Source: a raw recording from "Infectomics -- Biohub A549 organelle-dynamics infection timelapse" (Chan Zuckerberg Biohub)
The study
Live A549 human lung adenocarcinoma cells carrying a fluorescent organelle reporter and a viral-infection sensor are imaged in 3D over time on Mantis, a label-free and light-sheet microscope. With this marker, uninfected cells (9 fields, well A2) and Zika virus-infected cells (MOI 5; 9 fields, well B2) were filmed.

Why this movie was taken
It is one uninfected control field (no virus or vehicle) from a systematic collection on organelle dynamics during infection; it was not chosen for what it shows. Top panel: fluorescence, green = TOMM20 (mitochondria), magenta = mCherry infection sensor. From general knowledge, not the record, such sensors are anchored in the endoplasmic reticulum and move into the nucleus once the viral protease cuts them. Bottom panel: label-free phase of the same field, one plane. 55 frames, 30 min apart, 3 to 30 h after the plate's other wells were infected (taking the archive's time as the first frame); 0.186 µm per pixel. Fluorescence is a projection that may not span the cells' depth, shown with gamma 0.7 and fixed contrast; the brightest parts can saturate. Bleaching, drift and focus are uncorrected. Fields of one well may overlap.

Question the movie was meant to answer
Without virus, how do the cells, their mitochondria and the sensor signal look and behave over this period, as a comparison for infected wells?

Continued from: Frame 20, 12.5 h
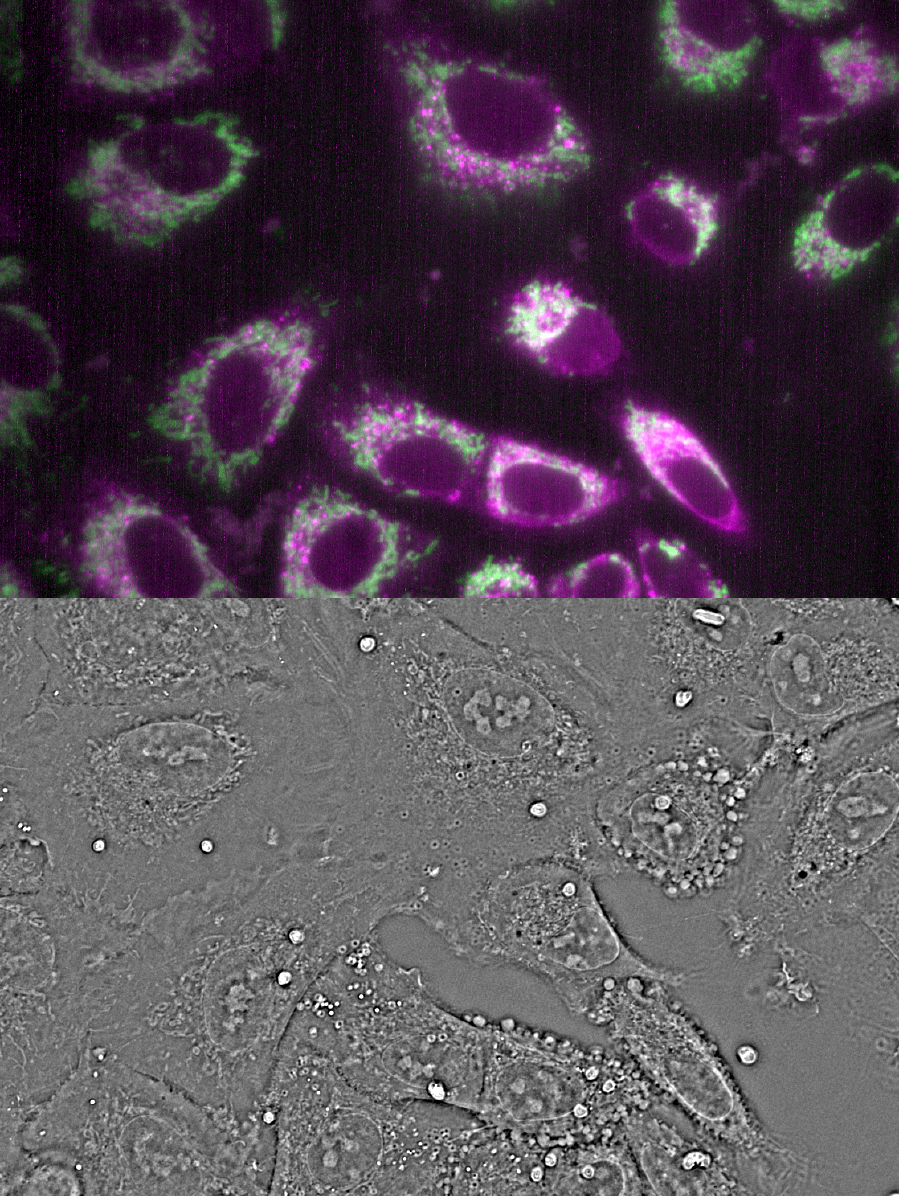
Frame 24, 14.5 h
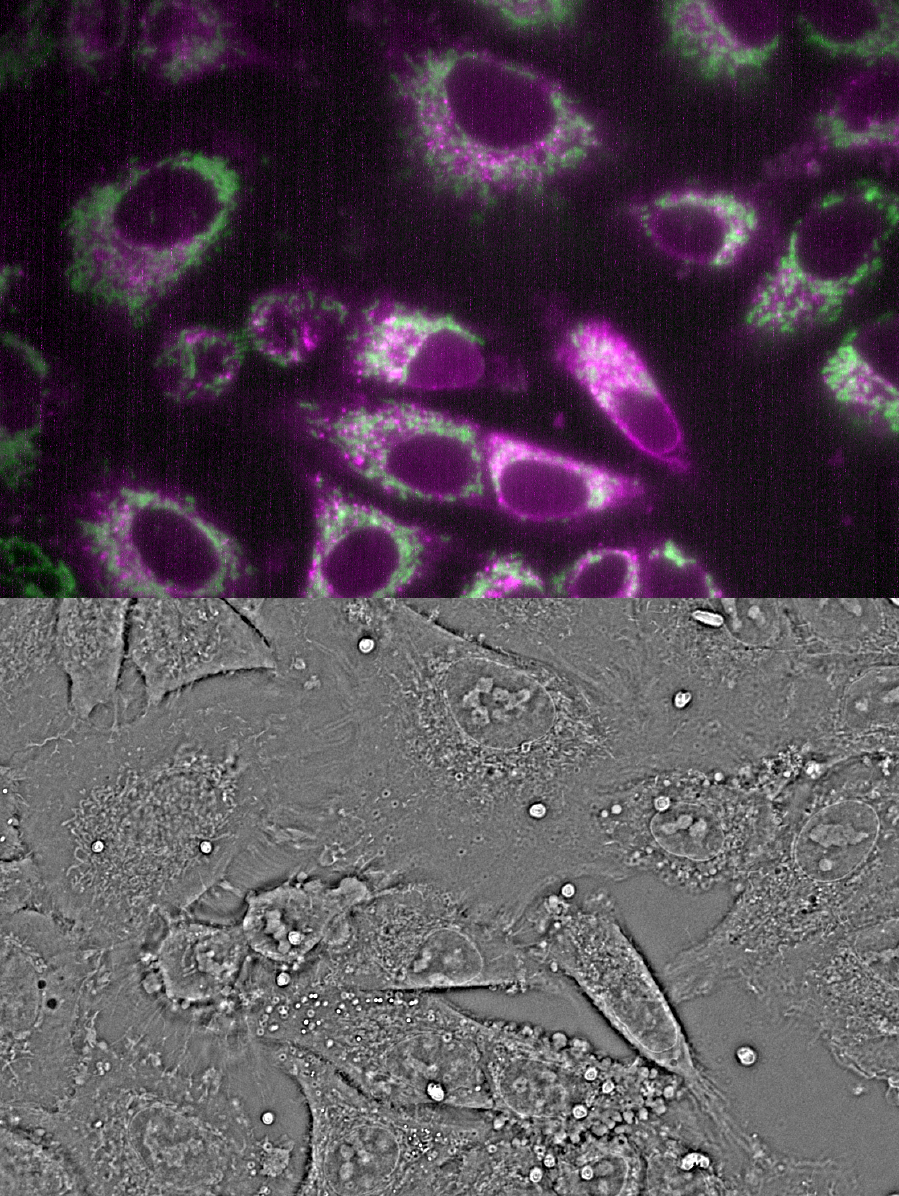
Two more uninfected cells divide. The cell left of the gap still has long mitochondrial tubules at 14 h, but its nuclear area has turned patchy and lost its smooth outline, probably marking mitotic entry; by 14.5 h it is two rounded, blebbing daughters. Their mitochondria are short, scattered pieces, fitting the Drp1-driven fission known in mitosis, although rounding could shorten their visible lengths. Neither daughter yet shows clear diffuse nuclear sensor. At the upper left edge, a cell rounded on retraction fibres at 14 h becomes two respreading daughters by 14.5 h.

The earlier left sister crawls leftward, mitochondria ahead of its nucleus, forming a straight, probably tension-bearing edge over the gap. Its nucleus still holds diffuse sensor about 4.5 h after division. The spindle cell advances alongside, then shortens by 14.5 h, leaving rear fibres.

The narrowed lower-cluster cell keeps an intact nucleus, weakening the mitosis suspicion. The older daughter flattens and blebs less, mostly along one edge.

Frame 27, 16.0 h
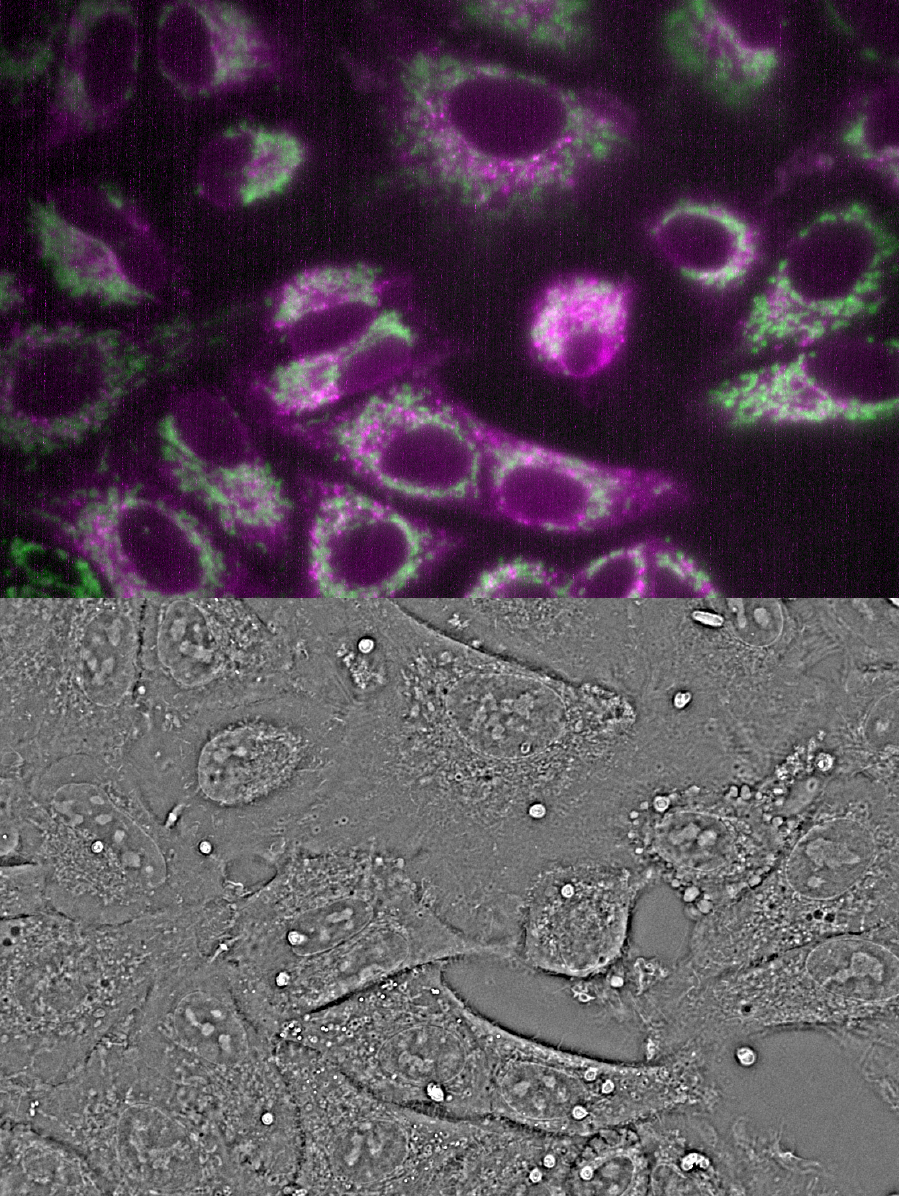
The large, flat upper left cell divides within 30 min. It still had spread mitochondria at 14.5 h, yet by 15 h it is furrowed on retraction fibres with a chromosome-like plate in each half. By 16 h its daughters have respread, and mitochondria that had ringed the right nucleus now pile on the side away from its sister. A small refractile body between them is probably the midbody. Both nuclei hold diffuse sensor, as do those of the previous pair left of the gap, which lacked it at 14.5 h. It reappears within about 30 min of division, close to each mother's earlier interphase level, so the nucleus probably regains its own pool as the envelope re-forms, without virus. That earlier pair has separated, one daughter nestling against the older left sister.

The spindle cell stays stretched until 15.5 h, then its rear lets go and it recoils into a compact block, leaving scraps behind. Its intact nucleus argues against prometaphase.

The narrowed lower-cluster cell relaxes, loses its blebs and dims in sensor, supporting compaction rather than mitosis. The older daughter's blebbing persists.

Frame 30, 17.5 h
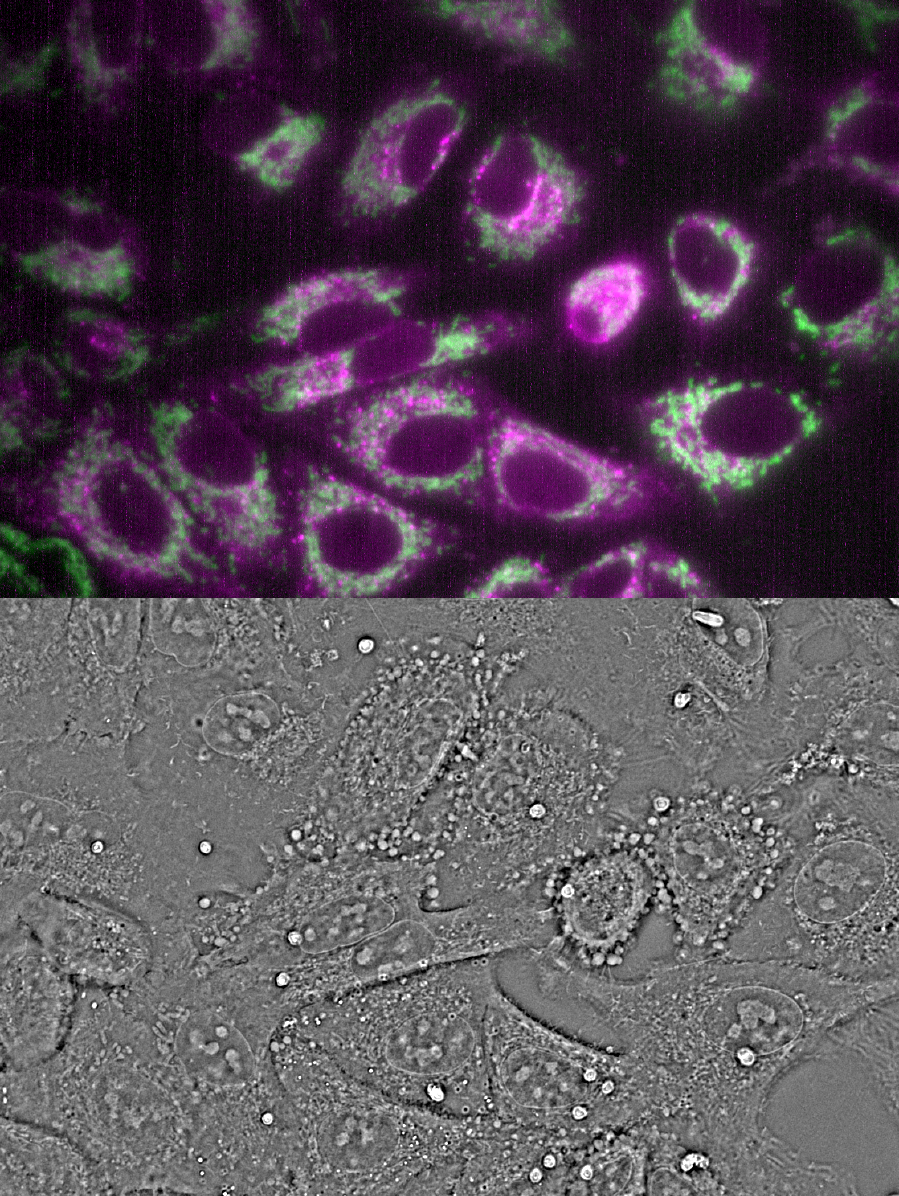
Two more flat cells divide, again without virus. The top central cell goes from a spread interphase form at 16 h to a rounded body on radiating retraction fibres at 16.5 h, with its mitochondria broken into short, scattered pieces; by 17 h it is two blebbing daughters. At 17.5 h they have respread, and each again gathers mitochondria on the side of its nucleus away from its sister. Diffuse sensor fills both nuclei, while brighter sensor lines part of each nuclear edge, probably endoplasmic reticulum or vesicles collected there. A left-edge cell rounds by 17 h and is two daughters by 17.5 h.

The former spindle cell rounds further and blebs all round, without dividing. Its nuclear void disappears at 16.5 to 17 h, then returns, so mitochondria probably passed over the nucleus. Early death is now harder to exclude, although its mitochondria remain crowded and textured.

The cell right of the gap advances leftward, and its leading mitochondrial pile spreads back around the nucleus.

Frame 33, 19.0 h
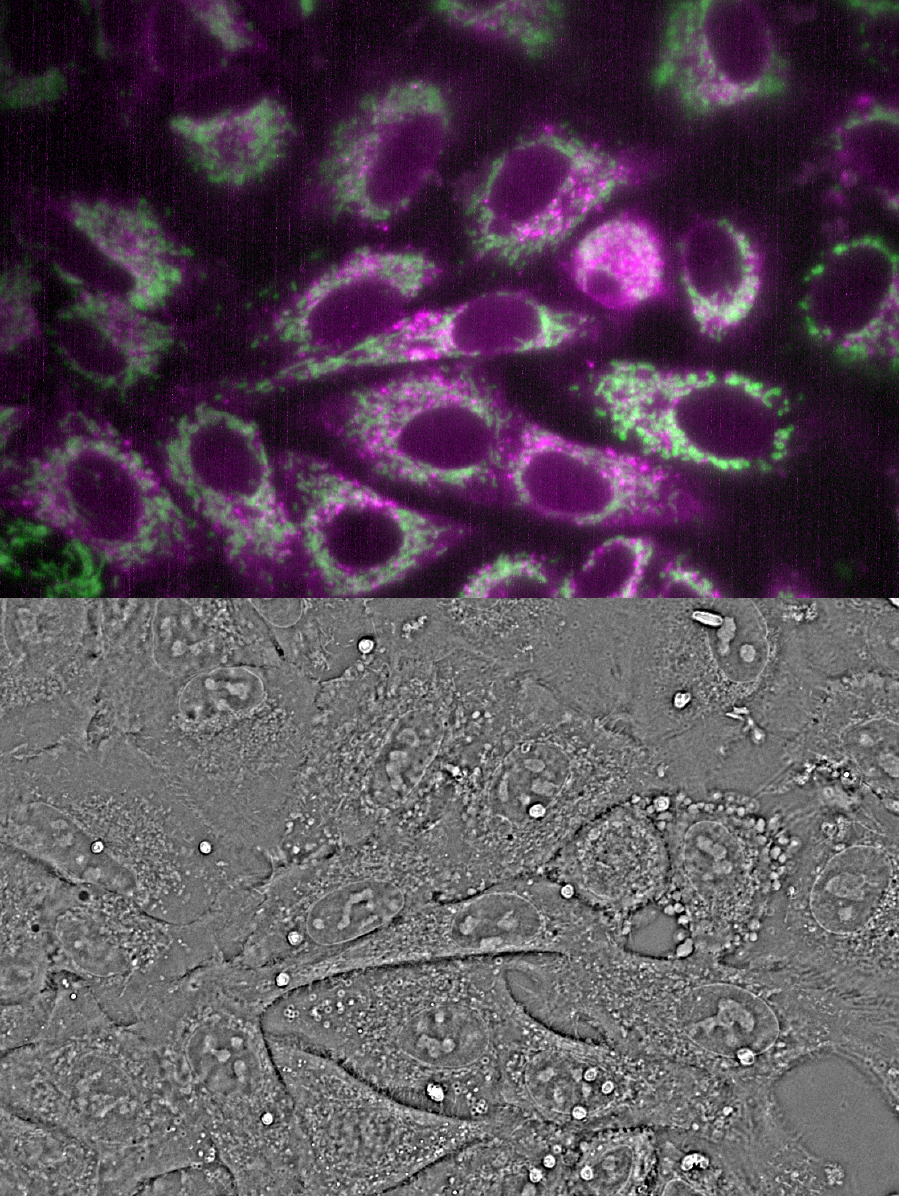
The former spindle cell recovers rather than dying: its blebs largely subside from 18 h, it broadens into a rounder, smoother body against its neighbours, and its mitochondria stay textured. Its void is smaller than neighbouring nuclei and fades again at 18.5 h, so it is probably a nucleus partly covered by mitochondria, although a vacuole is possible. I see no new division.

The top central daughters settle into interphase. Their blebs decline, nucleoli become clearer, and the right one's mitochondria spread around the nucleus as its perinuclear sensor line breaks up into scattered puncta. Diffuse nuclear sensor persists in both; in the left one it falls back to about the level of the mother's nucleus, so any excess after division is small and short. The left-edge pair flattens too.

In the former gap, the lower elongated cell crawls rightward. Its nucleus advances about 20 µm in 1.5 h, faster than its front, so mitochondria now trail in a long tail, with a sensor-rich cluster behind the nucleus. The cell right of the gap extends its lamella over most of the remaining crescent by 19 h. The older daughter keeps blebbing while its mitochondria shift to one side.

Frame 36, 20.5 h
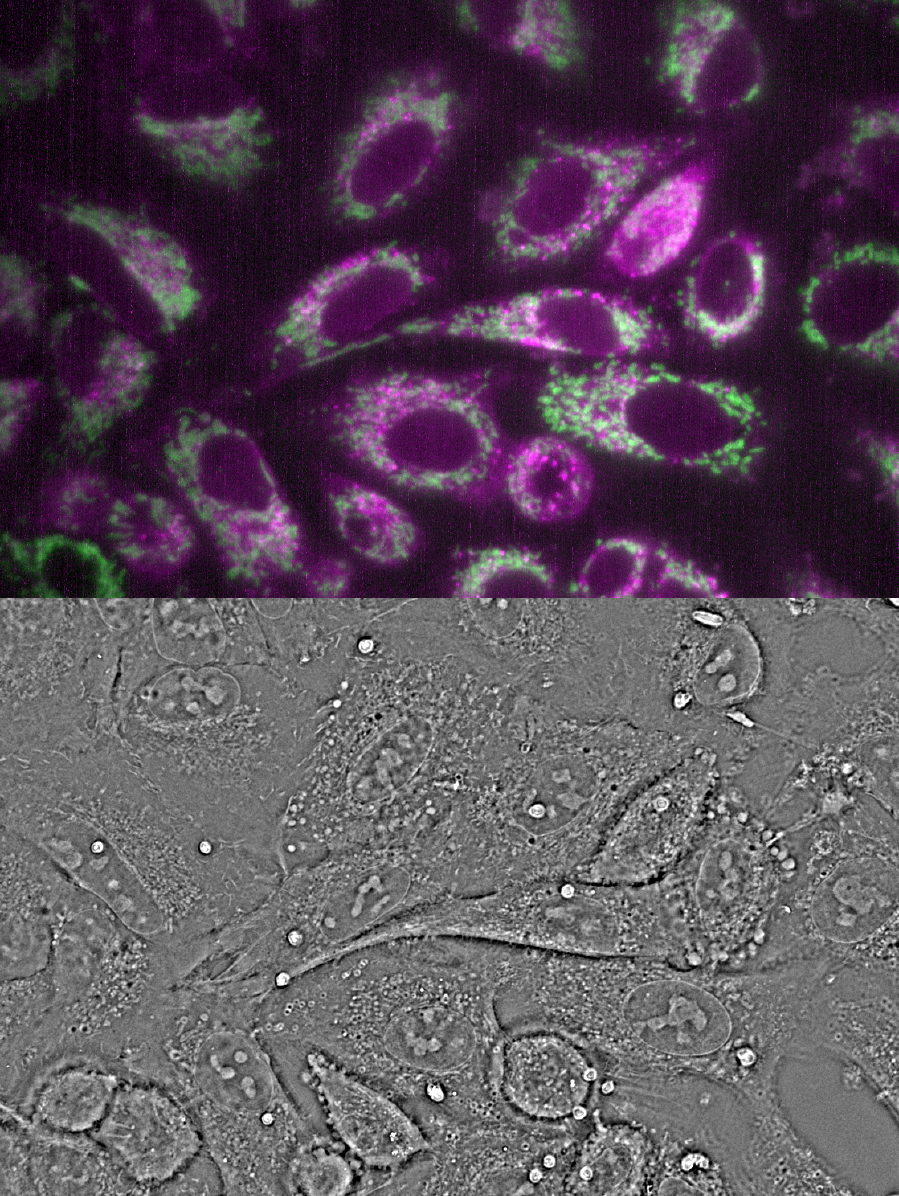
Another burst of divisions runs through the lower sheet. The bottom central cell is still flat at 19 h, but its nucleus has already lost its smooth outline and is darker in sensor than its neighbours' nuclei. It rounds by 19.5 h and becomes two daughters by 20.5 h. That early darkening fits freely diffusing nuclear sensor escaping at envelope breakdown, so some of the interphase haze is probably truly nuclear. The lower left cell rounds by 20 h and is two blebbing daughters by 20.5 h. The lower-cluster cell beside the gap keeps a clear nucleus until 20 h, then rounds within 30 min, its mitochondria and bright sensor puncta surrounding a dark centre, probably in prometaphase.

The former spindle cell elongates again into a tapered form, further evidence that it survived its rounding. The elongated cell continues rightward, its tail thinning as the sensor-rich cluster behind its nucleus disperses. The small hole beside the older daughter closes; that daughter still blebs.

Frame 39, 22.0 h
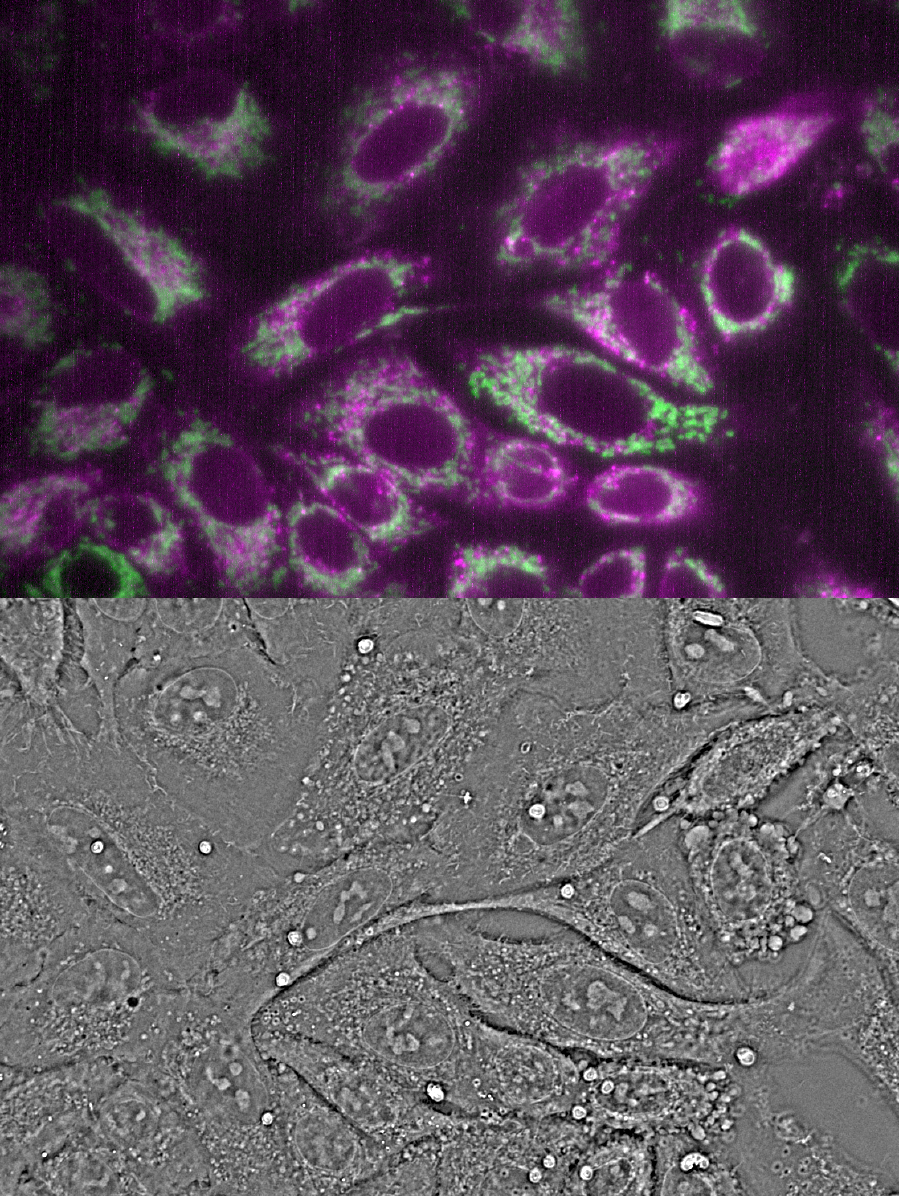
The cell that rounded at 20 h divides, confirming prometaphase: two daughters stand apart by 21 h, and by 21.5 h diffuse sensor fills the right one's nucleus, brighter than in nearby interphase nuclei, as their mother's also was. Mitochondria and sensor cross the left one's nuclear area, probably lying over or in a fold of the nucleus. The bottom central and lower left pairs flatten back into the sheet.

The former spindle cell crawls almost 25 µm toward the upper right, trailing a thin tail. At 21.5 h its rear holds a clear nucleus-like void with mitochondria ahead, supporting the earlier nuclear reading and its survival.

The elongated cell turns its front downward while its tail thins. Its mitochondrial file breaks by 21.5 h, leaving some far back in a tail that still looks continuous in phase. A small hole reopens under this arched, probably taut tail. The neighbour below shifts leftward, its nucleus advancing so that thick, short mitochondria collect behind it.

The older daughter still blebs, yet its mitochondria encircle the nucleus again.

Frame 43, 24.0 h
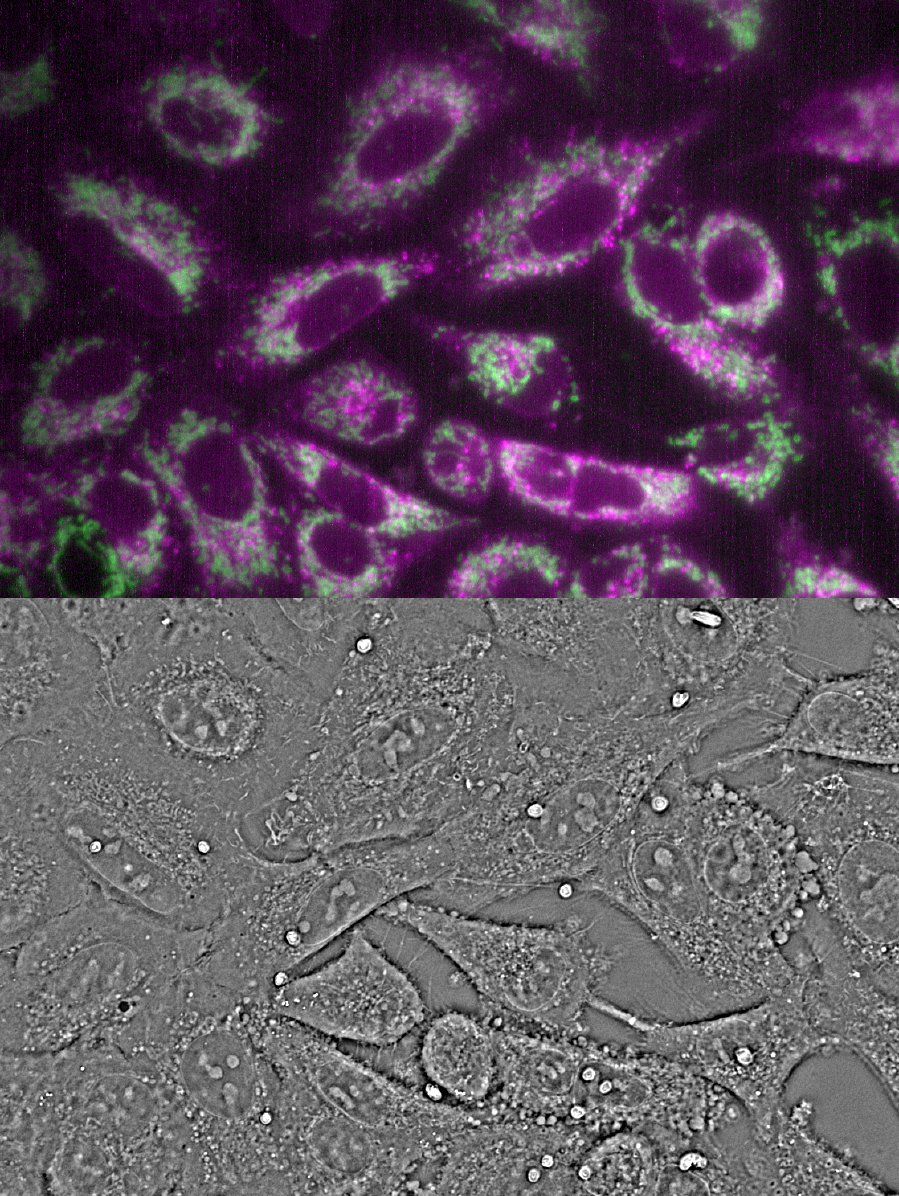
Two adjacent lower-sheet cells divide about half an hour apart. The first, with thick, short mitochondria, is flat with a clear nucleus at 22.5 h, rounds by 23 h and is two blebbing daughters by 23.5 h. Its mitochondria were already short before rounding, so not all such shortening reflects mitosis. By 24 h the left daughter respreads, its mitochondria piled away from its sister and faint sensor filling its nucleus. The left neighbour rounds by 23.5 h, with both markers excluded from its centre, and is two compact daughters by 24 h. As the dividing cells retract, the gap reopens.

The elongated cell's tail keeps mitochondria until 23 h, then lets go by 23.5 h; most mitochondria now lie on the side facing its downward front. The former spindle cell flattens at the right edge with a smooth nuclear envelope and nucleoli, confirming its survival.

The 21 h sisters press end to end, sensor brightening, probably through compaction. The upper left cell's mitochondrial pile re-forms a ring, and the older daughter still blebs.

